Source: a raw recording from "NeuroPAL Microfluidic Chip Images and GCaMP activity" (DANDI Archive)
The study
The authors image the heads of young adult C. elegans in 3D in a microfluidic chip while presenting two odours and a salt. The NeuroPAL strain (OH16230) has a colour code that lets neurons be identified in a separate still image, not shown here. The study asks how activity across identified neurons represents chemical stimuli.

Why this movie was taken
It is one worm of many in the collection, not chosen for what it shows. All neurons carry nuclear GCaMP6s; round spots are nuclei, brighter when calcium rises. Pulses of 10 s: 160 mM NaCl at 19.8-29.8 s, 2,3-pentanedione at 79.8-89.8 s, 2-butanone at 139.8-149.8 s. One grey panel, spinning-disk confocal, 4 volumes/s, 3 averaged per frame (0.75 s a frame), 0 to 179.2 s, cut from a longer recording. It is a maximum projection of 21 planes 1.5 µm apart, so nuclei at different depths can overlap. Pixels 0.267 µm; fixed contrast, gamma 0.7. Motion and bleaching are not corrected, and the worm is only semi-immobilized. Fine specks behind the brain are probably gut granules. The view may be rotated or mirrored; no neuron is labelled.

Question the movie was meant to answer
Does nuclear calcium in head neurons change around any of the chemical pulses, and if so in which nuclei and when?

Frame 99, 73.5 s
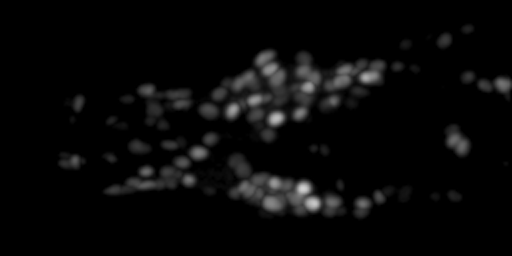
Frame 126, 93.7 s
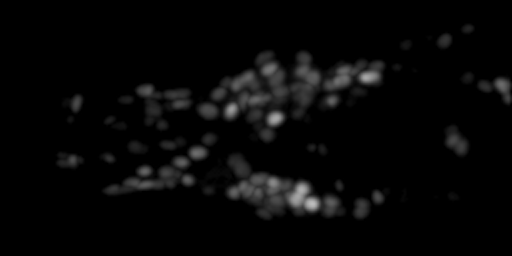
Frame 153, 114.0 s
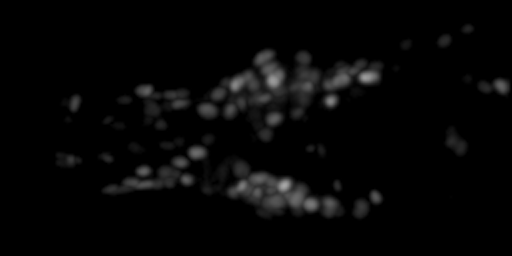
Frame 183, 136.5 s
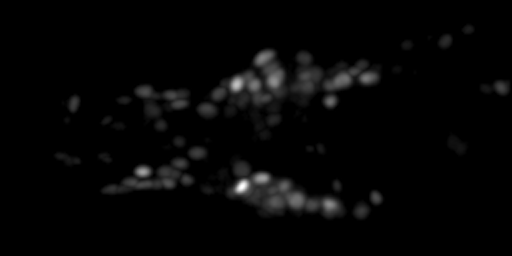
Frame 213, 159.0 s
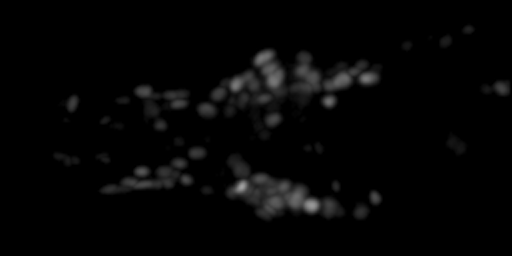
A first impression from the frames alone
The suppressed outer pair rebounds sharply after salt and butanone but only creeps back after pentanedione. Seen: the pair loses calcium in all three pulses. It recovers within seconds of the end of salt and butanone, but is still low at 93.7 s, and the clearer member regains signal only slightly by 107-117 s. Pentanedione was also the only pulse given during the second state. Inference: either the odour leaves a longer-lasting inhibition, or the network state gates the rebound. If the state does it, a sensory-like cell would be receiving strong feedback from the command network.

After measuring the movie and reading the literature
Silenced nerve cells recover slowly after one odour
In one worm a pair of head nerve cells silenced by three chemicals sprang back within seconds after salt and butanone but stayed silent for about 17 seconds after pentanedione, and in a second worm two cells recorded together took turns being slow after different odours, so overall brain state alone cannot set the delay.

Identity, dose and repeated trials sorted by brain state could not be tested here, so cause remains inferred.

Many sensory neurons fall silent when a chemical arrives and rebound when it leaves. The first reader saw an outer pair doing this with late recovery after pentanedione. That is real in this worm, on one trial per chemical. The clean upper cell fell 61%, 61% and 71% in salt, pentanedione and butanone; half recovery took 1.7, 22 and 1.7 s. The lower cell agrees for salt and pentanedione, but overlaps another nucleus and barely falls in butanone. Changing window and disc size leaves the result intact. Neighbours do not dip and return, and an odour-excited pair switches off in 1.7 s. The upper cell does not creep: it waits at its floor until about 106 s, then recovers nearly fully.

Is it brain state or the odour? The main movie cannot say. Recovery precedes the abrupt state switch at 114 s, but a command-like nucleus begins declining near 105 s. The decisive case is one other worm, other3: at the same moment after pentanedione one cell stayed shut while the opposite cell rebounded; after butanone the roles reversed. A global state alone cannot do that. other5 shows a weaker version, in which one cell failed blind selection. other4 is slow only after butanone; other2 is slow after butanone and partial after pentanedione.

In a blind search, 7 of 15 nuclei that fell in all three pulses rebounded after salt, were slow after one odour and faster after the other. Eight did not fit, five being slow after both odours. Two other5 cells were fast after both. Sham pulse times often yielded comparable counts, so the rule applies at most to a few strongly suppressed cells.

Projection could merge nuclei, which weakens the lower main cell and other5, but could not hide a rebound as large as those after salt in the upper main or other3 cells. Averaging to 0.75 s cannot create a 17 s delay. The excerpt ends 29 s after the last pulse, truncating some recoveries.

The cells may be AWC. AWC-ON senses butanone and AWC-OFF pentanedione, and AWC-ON recovers slowly from butanone above 11 uM. But both main-worm partners were slow after the same odour and began recovering together, which one AWC of each type does not predict. What I did not find in the passages read is opposite delays in two cells of one animal, seen clearly once. The source papers could not be opened.

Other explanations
1. Global network state gates the rebound. For: in the main worm pentanedione was the only pulse in the second state, both partners recover together, and a command-like nucleus at 312,203 begins declining near 105 s. Against: simultaneous opposite outcomes in other3, supported weakly by other5. As sole cause across worms 0.08; as a contributor to timing in the main worm 0.3, untested.
2. Pentanedione is always slow. Against: fast in other4 (1.25) and other3 top (1.24). 0.05.
3. Slow washout. Against: the odour-excited pair switches off in 1.7 s; other3 cells disagree at one moment. 0.05.
4. Depth shift, bleaching or projection overlap. Against for the main top and other3 cells: steady neighbours and large rebounds to other pulses. 0.03 for these; overlap may distort the main bottom cell after butanone (0.5) and the other5 pair (0.4).
5. Order or adaptation. Slow events occur in first, second and third position, though the first-position case rests on other4 (clear) and other5 (weak). 0.07.
6. Another OFF-type class, or two different classes, not the AWC pair. 0.4.
7. Spontaneous falls mistaken for responses. Sham counts show this is a real risk for weak cells; unlikely for the named cells, which drop in all three pulses by large amounts. 0.05.
Not meant to sum to one.

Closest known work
PMC4935464 (opened at selected passages; figure not seen): nearest. AWC-ON calcium is suppressed by butanone from 11 nM to 1 mM, overshoots on removal at 11 nM-11 uM and recovers only slowly above 11 uM. Same: slow return of an OFF cell after a strong odour. Differs: one odour, one AWC subtype, 30 s pulses, identified cell. Left as new: slow return after pentanedione, and opposite delays in two cells of one animal (1 clear worm).
PMC2213652 (opened at selected passages): only AWC-ON senses butanone and only AWC-OFF senses 2,3-pentanedione. Gives specificity; the passages read contain no post-odour calcium.
PMC12324235 (opened at selected passages): both AWCs respond to both odours though each is needed for attraction to one, partly unpublished; one may drive the other. Fits shared dips; no post-odour timing in the passages read.
PMC9232122 (opened at selected passages): AWC response inversion by odour context; returned passages do not address AWC recovery.
PMC3426523 (abstract only): model of AWC fall and rebound, larger after longer odour.
PMC5142811 (abstract only): asymmetric AWC dynamics to heat.

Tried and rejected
PC1 of all nuclei as state readout: dominated by drift and bleaching in the main movie, so individual switching nuclei were used. The bottom-edge nucleus 263,213 was first taken as partner; it fires irregularly. Candidates at 252,78 (other2), 294,57 (other4) and all in other6 follow spontaneous changes. Cells 310,147 and 321,151 in other2 are weak and stay low after both odours: they go against the rule. other5 196,102 and 204,89 are fast after both: also against. In other4, 312,148 and 345,193 stay slow after all three and 295,106 is slow after salt; main 353,205 and 324,193 only decline. Sham counts at offsets -8, 16, 24, 28 s against real: main 3, 20, 6, 7 v 8; other2 0, 1, 2, 0 v 3; other3 1, 0, 1, 4 v 3; other4 0, 0, 3, 7 v 11; other5 0, 7, 0, 5 v 4; other6 2, 2, 1, 1 v 2. Several shams fall inside real rebound or overshoot decay, so they are a harsh control, but selection by drop alone is not specific. The other3 bottom ratio of 8.03 has a near-zero denominator; raw values are used. Searches in checks gave nothing closer.

